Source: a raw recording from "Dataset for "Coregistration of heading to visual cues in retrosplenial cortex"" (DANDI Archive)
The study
The authors image calcium activity in mouse posterior dysgranular retrosplenial cortex, in local excitatory neurons or in incoming axons, while the mouse's heading relative to a cue-bearing chamber changes. They ask how this cortex aligns the sense of heading with visual landmarks.

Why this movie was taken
It is one of many recordings, not chosen for what it shows. Awake head-fixed female mouse SKKS093 (genotype listed as TITL-GCaMP6s, with AAV-Syn-GCaMP6s in the anterodorsal thalamic nucleus). Two-photon imaging of that nucleus's axons in retrosplenial cortex; stray labelled cell bodies or dendrites may show. Brightening reports calcium rises from firing. Left: fluorescence. Right: dF/F against each pixel's 25th percentile in the clip (-18.5% black, +154.6% white). A motor turns wall and floor around the mouse; the wall pattern (stars and bars) repeats every 180 degrees. First rotation block, lit according to the protocol. Full turns end at 18.1, 35.9 and 53.6 s; cue positions were not recorded. 150 frames, 0 to 59.6 s, each averaging 4 raw frames (about 0.4 s, assuming 10 raw frames/s; the file states about 20). Pixels 1.82 µm. Sideways motion is corrected; focus shifts remain and can change the whole field suddenly. Brief events are blurred by averaging.

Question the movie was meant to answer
Does activity of these axons vary with heading relative to the chamber, and does any pattern recur within or across turns?

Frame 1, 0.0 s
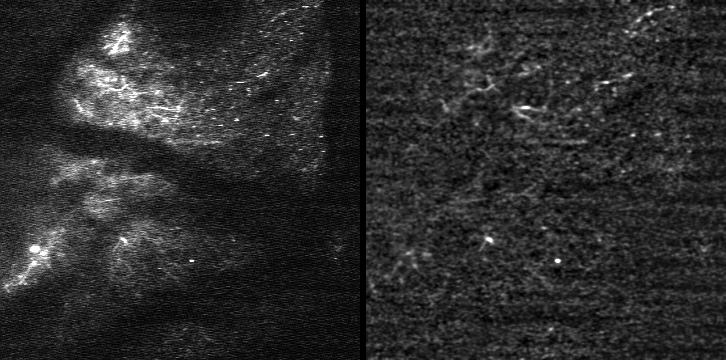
Axons from the anterodorsal thalamic nucleus carry the head-direction signal into retrosplenial cortex. In other work, each thalamic head-direction cell fires most around one preferred heading, and vestibular input and visual landmarks together keep that heading estimate anchored. When an axon fires, calcium enters through voltage-gated channels, especially at boutons, and GCaMP6s brightens, then decays over a second or so, so each axon's fluorescence is a smoothed record of its spiking. Here the head is fixed and the chamber turns, so vestibular cues for rotation are largely missing and vision has to drive any heading signal. Because the walls repeat every 180 degrees, a purely visual response could recur twice per turn, whereas a single-heading response should recur once.

At the start, the axons form a dense plexus of fine, branching and beaded processes, broken up by dark bands that are probably shadows of surface vessels. Most of this plexus sits near its own low level, while a few elements are raised: a forked segment and a thin branched process within the densest patch, a beaded string at its far side, and isolated bouton-like spots. Such sparse activity suits a population in which few axons prefer the current heading, but one frame cannot show tuning. The round bright body beside a thick process, possibly a stray labelled cell, shows little rise.

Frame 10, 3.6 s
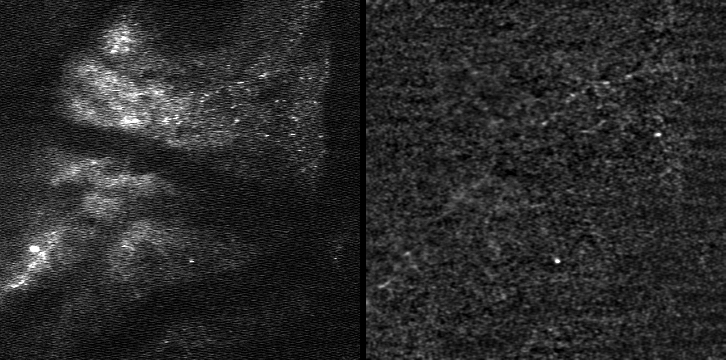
Different axons are active at different moments as the chamber covers roughly the first fifth of a turn. In the dense patch, the forked segment and thin branched process dim together and are nearly back to baseline by about 1.2 s. That pace fits GCaMP6s decay after spiking has stopped or slowed. The beaded string beyond the patch outlasts them, staying raised to about 3.2 s, so its parent axon probably kept firing longer. Near 1.6 s, thin processes around the bouton-like spot in the lower patch brighten briefly, then both they and the spot fade. By 3.6 s the string is weaker, while a row of faint beads has appeared in line with it, perhaps more of the same axon.

This staggered turnover is what axons with different preferred headings would produce, but spontaneous firing would look similar. A small focus shift may contribute, because the dense patch also loses fine detail. One isolated spot stays bright throughout, showing no heading-related change so far.

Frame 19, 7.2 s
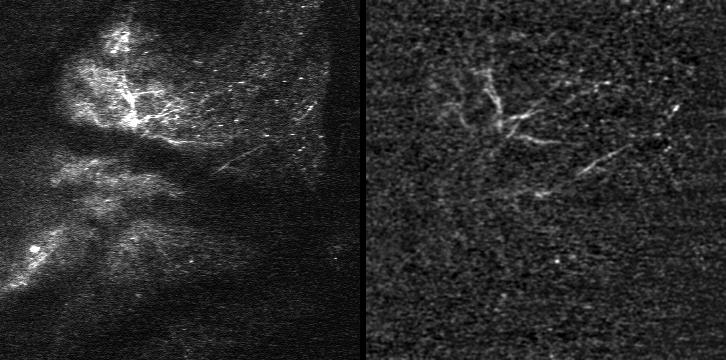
Activity in the dense patch comes as a brief transient in one small group of axons. A pair of diverging thin processes starts to brighten at 4.0 s, peaks near 4.8 s and is almost gone by 6.4 s. The two branches rise and fall together, so they are probably collaterals of one axon, or axons firing together. The roughly 1.5 s decline fits GCaMP6s decay after a short burst, perhaps with some continued firing.

By 7.2 s, about 140 degrees into the turn if speed is steady, a different, wider set has appeared: branches meeting at one point in the patch, a long straight process in the dark band beyond it, and bouton-like spots at the far side. The branches grow brighter over two frames, and the patch's fine detail outside them stays as steady as between other neighbouring frames. The thick process near the round body had already dimmed slightly by 4.8 s, well before this set lit. Shared firing is therefore more likely than other fibres coming into focus, though a small shift cannot be excluded. Heading tuning remains untested within this first partial turn.

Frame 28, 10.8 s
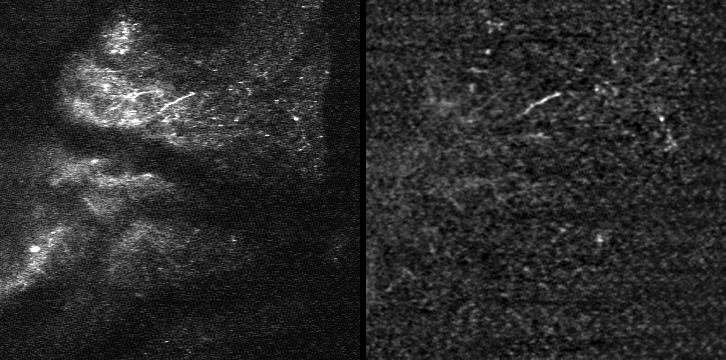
The axons lit at 7.2 s go quiet one after another, and a different axon then becomes bright. The branches meeting in the dense patch fade gradually, are weak by 8.8 s and almost gone by 10.4 s, a pace that fits GCaMP6s decay with some continued firing. The straight process in the dark band is nearly lost by 8.0 s, fast for this indicator, so it may have left focus. A straight process in the lower patch peaks at 8.4 s and fades by 9.6 s, probably a brief burst in another axon.

The walls repeat near 9.0 s if speed is steady, yet the dense patch is quieting then, giving no clear sign of a repeat of its starting activity. At 10.8 s, a single unbranched process at the patch's far edge flares within one 0.4 s frame. Rapid calcium entry could do this, but other fibres in the patch change too, so a focus shift may contribute. Some bouton-like spots stay raised from about 9.6 s.

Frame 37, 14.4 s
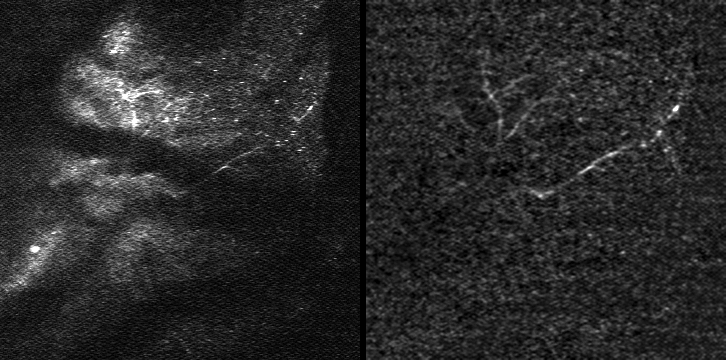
The axons fall quiet, then a connected set of fibres appears together between 13.6 and 14.4 s. The process that flared at 10.8 s is much weaker by 11.2 s and gone by 12.0 s. Such a loss is fast for GCaMP6s, so it may also have left focus. Only a faint process and scattered bead-like signals follow.

By 14.4 s, branches converge in the dense patch, and a straight process crosses the dark band into the beaded string at the far side, probably one axon with boutons. The straight process runs exactly where one lit at 7.2 s, so it is probably the same axon active again; the branches resemble the earlier ones less closely. Shared firing could relight these fibres. The tissue around the branches darkens and the thick process by the round body dims by about a tenth over the same second or so, however, so a small focus shift probably contributes.

The two appearances are about 7.2 s apart, roughly 143 degrees at steady speed, matching neither the 180-degree wall repeat nor a full turn. This recurrence therefore gives no good evidence of heading tuning.

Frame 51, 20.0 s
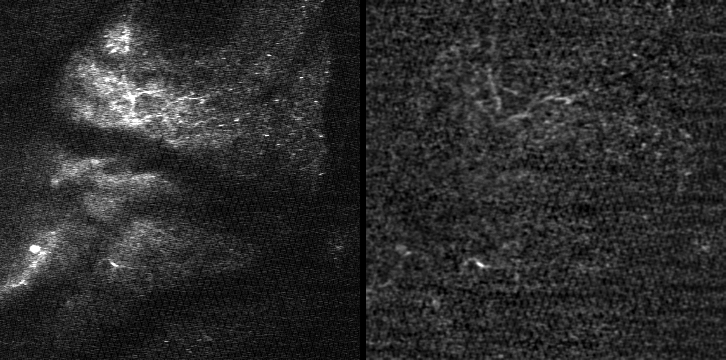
The axons that lit at 14.4 s drop out at different times, and a larger branching set then flares as the first turn ends. The branches in the dense patch are largely gone by 15.2 s, but the straight process and its beads last to about 16.4 s, so that axon probably fired longer or stayed in focus. By 18.0 s a thick process and diverging branches stand out in the patch, with a long fibre running along its edge to the far side. They are weaker at 19.2 s and mostly gone by 20.0 s, consistent with a burst and GCaMP6s decay. The thick process follows the main branch lit near 7.6 s, so this axon has probably fired twice, at headings about 210 degrees apart, nearer the wall repeat than a full turn but matching neither closely.

In the lower patch a short segment brightens at 16.4-17.2 s and vanishes by 18.0 s; at 20.0 s a different, curved segment lights roughly 40 µm away. The first segment's loss is fast for the indicator, and the round body looks larger at 20.0 s, so focus may be shifting slightly.

At 20.0 s the chamber is back near its 1.9 s heading, but the beaded string active then is not clearly relit. This first cross-turn comparison does not support stable tuning of that axon, though focus may hide it.

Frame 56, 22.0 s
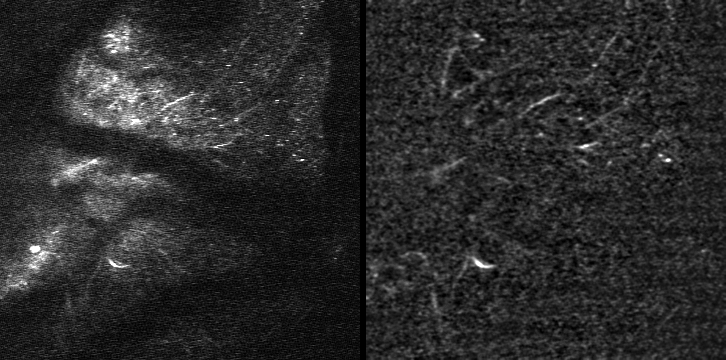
Axons across several patches change together here, so a slow focus drift may add to real firing. The dense patch's branches, still visible at 20.0 s, are lost by about 21.2 s and the tissue there turns more granular, while thin fibres appear at the patch's near edge, on its far side and below the round body. A forked process in the lower patch peaks at 20.4 s, keeps more than half its rise one frame later and is mostly gone by 22.0 s, as after a brief burst.

Two other axons also look like firing. A straight process in the dense patch brightens to a peak near 21.2 s and dims by 22.0 s. It has the same place and shape as the process that flared at 10.8 s, so it is probably one axon active at headings about 207 degrees apart, closer to the wall repeat than to a full turn, though one pair proves neither. The lower patch's curved segment brightens until about 20.8 s and stays high, probably from continued firing. At about 20 degrees per second, its 2 s of activity spans some 40 degrees, which would fit inside a typical head-direction tuning curve. Stable focus could look the same, and one pass cannot show tuning.

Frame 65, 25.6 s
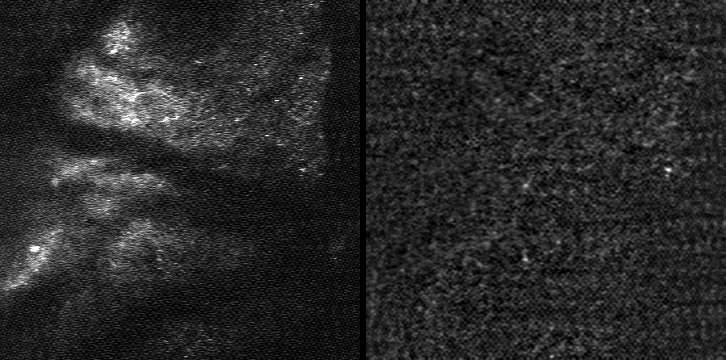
The active axons fall quiet over this interval, most of them gradually, as expected when firing stops and GCaMP6s decays. The process at the dense patch's edge, bright until 22.4 s, is weak by 23.2 s and nearly gone by 24.0 s. The lower patch's curved segment shrinks and dims more slowly, is still visible at 24.8 s and is lost by 25.6 s. Its activity therefore lasted about 5 s, or nearly 100 degrees of rotation, wider than the 40 degrees noted earlier; that could still suit a broad head-direction response, slowed by the indicator. Beside it, a straight process appears by 24.0 s, peaks near 24.4 s and fades, probably a short burst in another axon or branch.

At 24.8 s the chamber is close to its 7.2 s heading, yet the converging branches and straight process seen then are absent. This argues against stable tuning of that set, although the dense patch's changing texture suggests a different focal plane could be hiding it.

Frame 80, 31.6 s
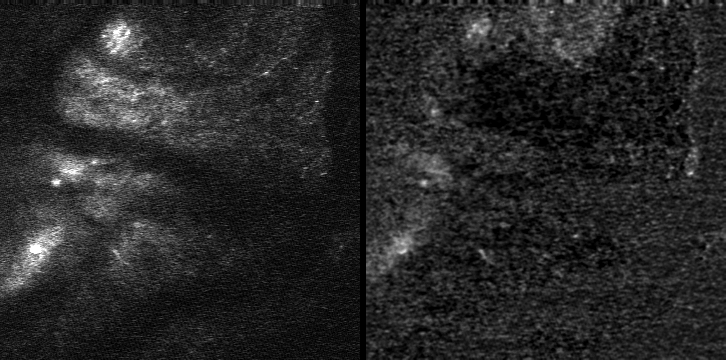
A few axons become active as the quiet spell ends, before a focus change dominates the view. Little rises until about 27.6 s apart from bouton-like spots at the far side. By 28.8 s a straight, thick process stands out in the small patch above the dense one, and a forked process lights in the lower patch. The straight process stays raised through 30.4 s, which suggests continued firing, whereas the fork dims to a faint line by 29.6 s, as after a short burst. Its oblique trunk is faintly raised again by 31.2 s.

At 31.6 s, the small upper patch and the thick process with its round body brighten while the dense patch darkens and the straight process vanishes. Such broad, opposite changes point to a focus shift, not axons firing together.

The fork comes about 170 degrees after the lower-patch fork at 20.4 s, close to the wall repeat, but the two lie roughly 45 µm apart and so are different fibres, which removes that pair as evidence for a repeat. The converging set seen at the matching first-turn heading, near 14 s, is absent at 31.6 s, but the focus shift makes that comparison unreliable.

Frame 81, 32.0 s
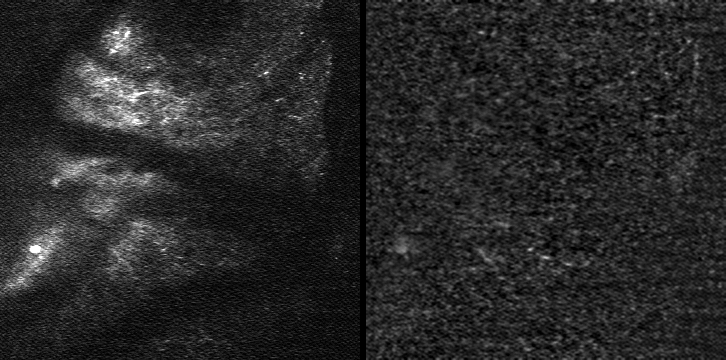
The imaged plane snaps back to its usual depth, so the axons now show mostly resting fluorescence. Within one 0.4 s frame the dense patch regains its fine branches, yet these sit near baseline in dF/F, so they are visible without clearly firing. The small upper patch and thick process lose most of their rise at the same moment, much faster than GCaMP6s decays, confirming that the 31.6 s change was mainly focus. Only a weak rise remains at the round body.

The lower patch's short oblique segment stays faintly raised through the refocusing, which suggests some real activity. Beyond it, a row of bright beads appears, probably boutons along one axon starting to fire, although refocusing could also have exposed them.

The chamber is now near its 14.1 s heading, and the converging set is still absent with the plane recovered. This further weakens the case for stable tuning, unless those fibres lie at another depth.

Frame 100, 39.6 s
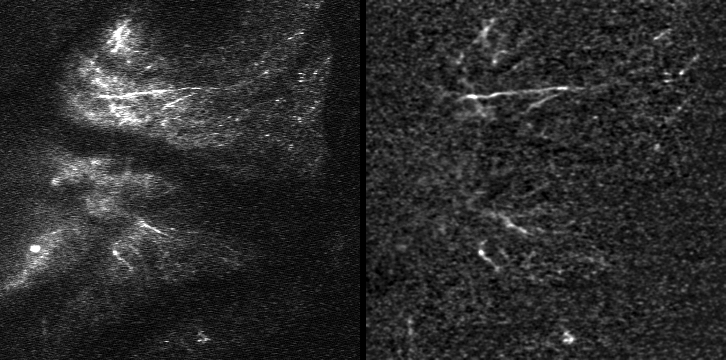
Sparse, staggered activity gives way to many fibres lighting together early in the third turn. The bead row seen at 32.0 s is gone by 33.2 s, so it did not begin sustained firing. The lower patch's oblique segment brightens by 33.2 s and is weaker by 36.0 s; it lies on the trunk of the 28.8 s fork, so this fibre has been active on and off over roughly 150 degrees or more, too broadly to mark one heading. A bouton-like spot with a short process at the dense patch's edge appears by 34.4 s and is nearly gone by 37.2 s. A small cluster far below is strongest near 36.0 s and again at 39.6 s.

By 39.6 s a long straight process crosses the dense patch, with what looks like a side branch, while fibres brighten above it and in the lower patch. Calcium entry could do this, but the thick process by the round body has dimmed since about 38 s, so focus may contribute.

The chamber is near its 21.8 s heading. The apparent side branch follows the course of the straight process that peaked at 21.2 s, so it may be that axon active again at almost the same heading, the best cross-turn match so far. The same axon also flared at 10.8 s, however, at a very different heading, and the curved lower-patch segment active one turn earlier is absent.

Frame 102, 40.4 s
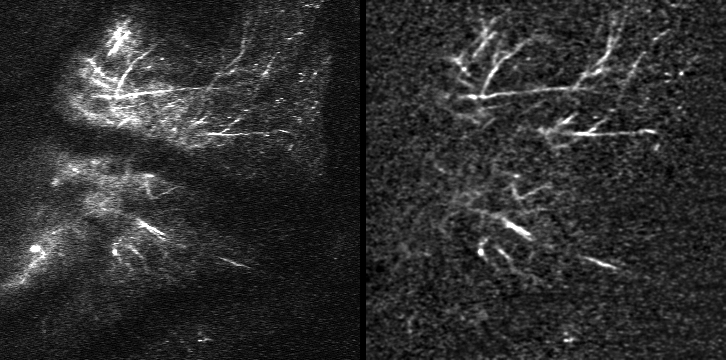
More axon branches appear across several patches within 0.8 s, too widespread a change to attribute to one axon's burst. The long process in the dense patch stays bright while branches emerge around its near end and an ascending fibre appears at its far end. These could be arbors of one axon, though crossing fibres would look the same. Along the patch's far margin, a second straight process with short branches strengthens over two frames; in the lower patch, an oblique segment brightens and a separate segment appears beyond it.

Near-synchronous firing is the likelier cause, because the patch's fine detail outside the lit fibres barely changes. The round body changes shape and its process sharpens, so a small focus shift may still contribute. The apparent side branch of 39.6 s fades while the long process persists, which supports its being a separate axon, the one active near 21 s.

The chamber is near its 4.8 s heading, when diverging processes peaked in this patch, but those processes are not relit. The long process and far-margin fibres also run along different courses from the 7.2 and 14.4 s sets. This mass activation therefore recalls no earlier pattern at this heading.

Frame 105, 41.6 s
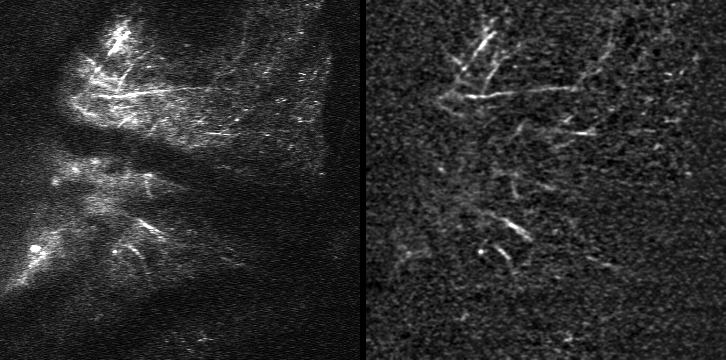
The axons that lit up around 40.4 s now fade, mostly over about 1.2 s, so their firing has probably stopped or slowed and GCaMP6s is decaying. The far-margin process dims until only a short stretch remains, and the ascending fibre at the end of the long process weakens. The long process itself fades less, as does the lower patch's oblique segment, so those axons may still be firing. The isolated segment beyond it is faint by 41.2 s. The straight process above the dense patch stays bright; it lies where a similar process lit at 28.8 s, at a heading more than 100 degrees away, so it probably does not mark one heading. The short segment by the bouton-like spot shows more of its length. With a weak rise around the round body, that suggests some focus drift.

This gradual decline supports real firing more than the abrupt onset did. The heading is close to that near 23.5 s, but neither the process then fading at the dense patch's edge nor the curved lower-patch segment is active now; the short segment here is a different fibre. This cross-turn comparison shows no repeat.

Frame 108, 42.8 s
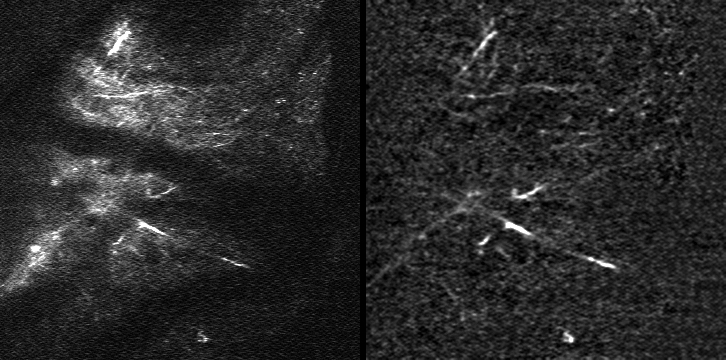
Axon activity moves from the dense patch to the lower patch. The dense patch's long process and far-margin fibres keep dimming gradually, as expected when firing stops and GCaMP6s decays. In the lower patch, the oblique segment fades further to 42.0 s, then brightens strongly by 42.4-42.8 s, together with the isolated segment in line with it. Their shared timing and alignment, in this rise as in the one at 40.4 s, suggest one axon firing a fresh burst, with its middle stretch outside the focal plane; I earlier treated them separately.

A hooked segment nearby and the small cluster far below also rise. However, the bouton-like spot gives way to a short process, the curved segment fades, and faint lines converge beside the lower patch, so a focus shift probably contributes.

Straight lower-patch processes peaked near 8.4 and 24.4 s, at headings within roughly 30 degrees of this one, but they ran at different angles and in different places, so they were other fibres. The oblique axon itself has been raised since about 38.8 s, through roughly 80 degrees of rotation, with a dip between two bursts. That is broad but possible for one head-direction response, and a single pass cannot show tuning.

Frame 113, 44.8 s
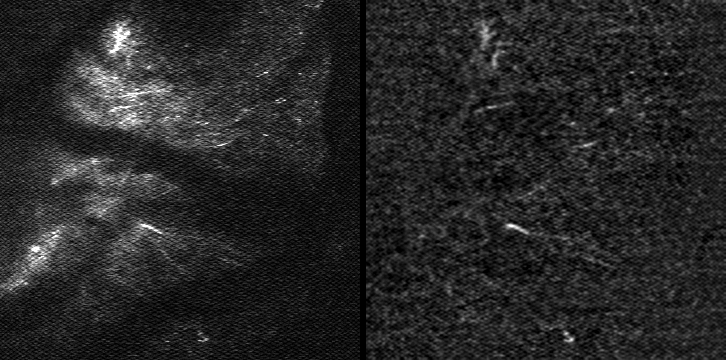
The lower-patch axon's burst is ending, while other axons at the dense patch's far margin fire briefly. The oblique segment stays bright until about 44.0 s, then dims slowly. The isolated segment in line with it fades sooner and is almost gone by 44.8 s, but a faint line now runs between them, which supports one axon tilted through the focal plane. The hooked segment and short process also fade over 1 to 2 s, consistent with GCaMP6s decay.

At the dense patch's far margin, a short segment and a curved fibre beyond it brighten from 43.2 s, peak near 43.6-44.0 s, then weaken, probably a short burst. The short segment has the same place and shape as the edge process of 22.4 s, so it is probably the same axon, now about 75 degrees later in heading. That is not a close once-per-turn match, though a broad or shifting preferred heading could include both. The small upper patch's straight process becomes branched between 43.6 and 44.0 s, which suggests another focus shift.

The oblique segment is not the one active at 33.2 s, because both were visible side by side at 39.6 s. Its activity has therefore been seen in this turn only.

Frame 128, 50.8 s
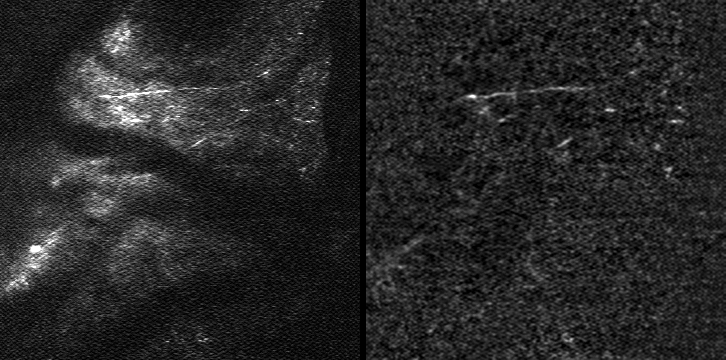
A new axon burst dominates this interval: a forked process in the lower patch goes from barely visible at 46.8 s to intensely bright by 48.0 s, then dims to a thin line by 49.6 s and a trace by 50.8 s. Its branches fade together over 2 to 3 s, as expected for one fibre whose firing stops while GCaMP6s clears. Before it, the oblique segment finishes its decay by about 46.8 s. A bouton-like spot and thin fibres lit with the fork vanish by 48.8 s, so focus probably contributes there.

The 28.8 s lower-patch fork came within about 30 degrees of this heading one turn earlier, but it lay roughly 85 µm away, so it was another fibre. The present fork was not active in earlier turns, which gives no sign of once-per-turn firing.

By 50.8 s a long process crosses the dense patch, with beads at the far side. It retraces the long process of 40 s, so the same axon is probably active again after roughly 220 degrees of rotation. A fresh burst is plausible, though simultaneous changes in patch texture suggest a focus shift too.

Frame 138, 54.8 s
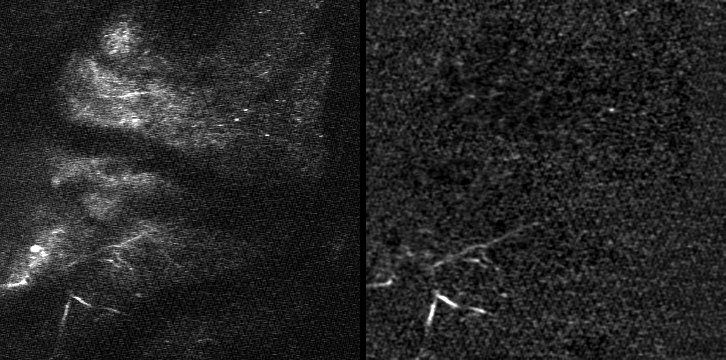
The dense patch's long axon finishes a burst, then a separate group of fibres below it lights up as the fourth turn begins. The long process is brightest near 51.6 s, then dims along its whole length to a short stretch by 54.0 s and a trace by 54.8 s. This gradual loss over about 3 s fits GCaMP6s decay, supporting firing over the focus shift I raised at 50.8 s. No similar process was noted one turn earlier, near 34 s. Its course is the same as that of the long process near 40 s, so one axon has probably had two bright periods roughly 220 degrees apart, matching neither a full turn nor the wall repeat.

In the lower patch, a short curved segment appears at 54.0 s; by 54.8 s a long oblique fibre joins it, with a bright, sharply angled fibre beyond. A short fibre along the thick process by the round body lights with them. Shared firing is the likelier cause, because neither the dense patch's texture nor the general brightness of the thick process changes much. The angled fibre was not active at matching headings in earlier turns.

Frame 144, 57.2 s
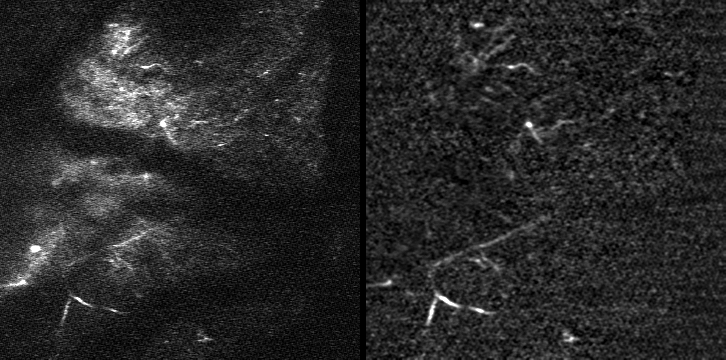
An axon in and below the lower patch keeps firing, or stays in focus, while other axons start a staggered sequence around the dense patch. The angled fibre brightens to about 55.6 s, then declines only slightly by 57.2 s, so it stays strongly lit through some 50 degrees of rotation. A faint link joins it to the long oblique fibre at 55.2 s and again at 57.2 s, so they are probably branches of one axon rather than the separate fibres I described.

At the dense patch's far side, a short curved process appears by 55.6 s, peaks near 56.0 s and is nearly gone by 57.2 s, as after a brief burst. It is probably the axon active at 22.4 and 44.0 s, now about 40 degrees before its second-turn heading and about 115 degrees before its third-turn one, so its timing is not locked closely to the chamber. A bouton-like spot with a short process lights from 56.4 s and stays bright; the same spot lit near 35 s, at a heading roughly 90 degrees away. A wavy process and branches toward the small upper patch appear together by 56.8 s, with changing texture there, so focus may contribute.

The small cluster far below reappears at its 39.6 s heading. However, it also rose near 36.0 and 42.8 s, so this match is weak, and the long process of 39.6 s is absent.

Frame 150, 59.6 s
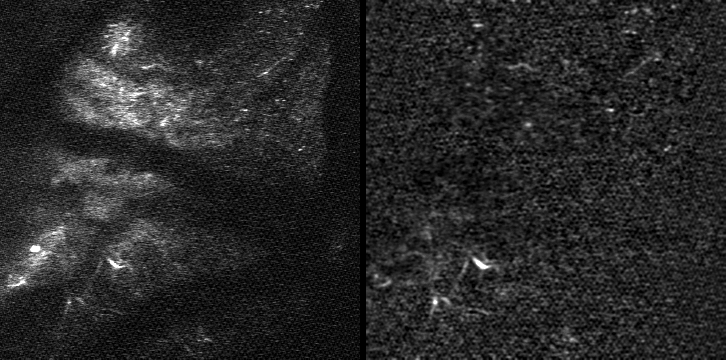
The angled fibre's firing is probably slowing while another axon in the lower patch becomes active. The angled fibre dims over about 2 s, as expected from GCaMP6s decay, leaving a bright bouton-like spot at its bend. The long oblique fibre is nearly lost by 58.0 s, so my one-axon reading is less secure, unless that branch left focus. A short curved segment replaces the faint lines beside it at 58.0 s and stays bright to the end, with a thin descending process from 58.4 s. The thick process by the round body brightens as this starts, so focus may contribute.

In the dense patch, a straight process appears at 57.6 s and fades over the next second, while the bouton-like spot and wavy process fade gradually. This straight process lies where one lit at 21.2 and 39.6 s. If all three are one axon, it has been active within about 20 degrees of the same heading in three successive turns, the best once-per-turn candidate. It also flared at 10.8 s, however, more than 130 degrees from these headings, and was not seen at the matching heading in the first turn.

The curved lower-patch segment has the shape and place of the one lit at 20.0-25 s, at an overlapping heading, but it was absent at that heading in the first and third turns. Overall, these axons show changing activity, but no heading tuning is established.

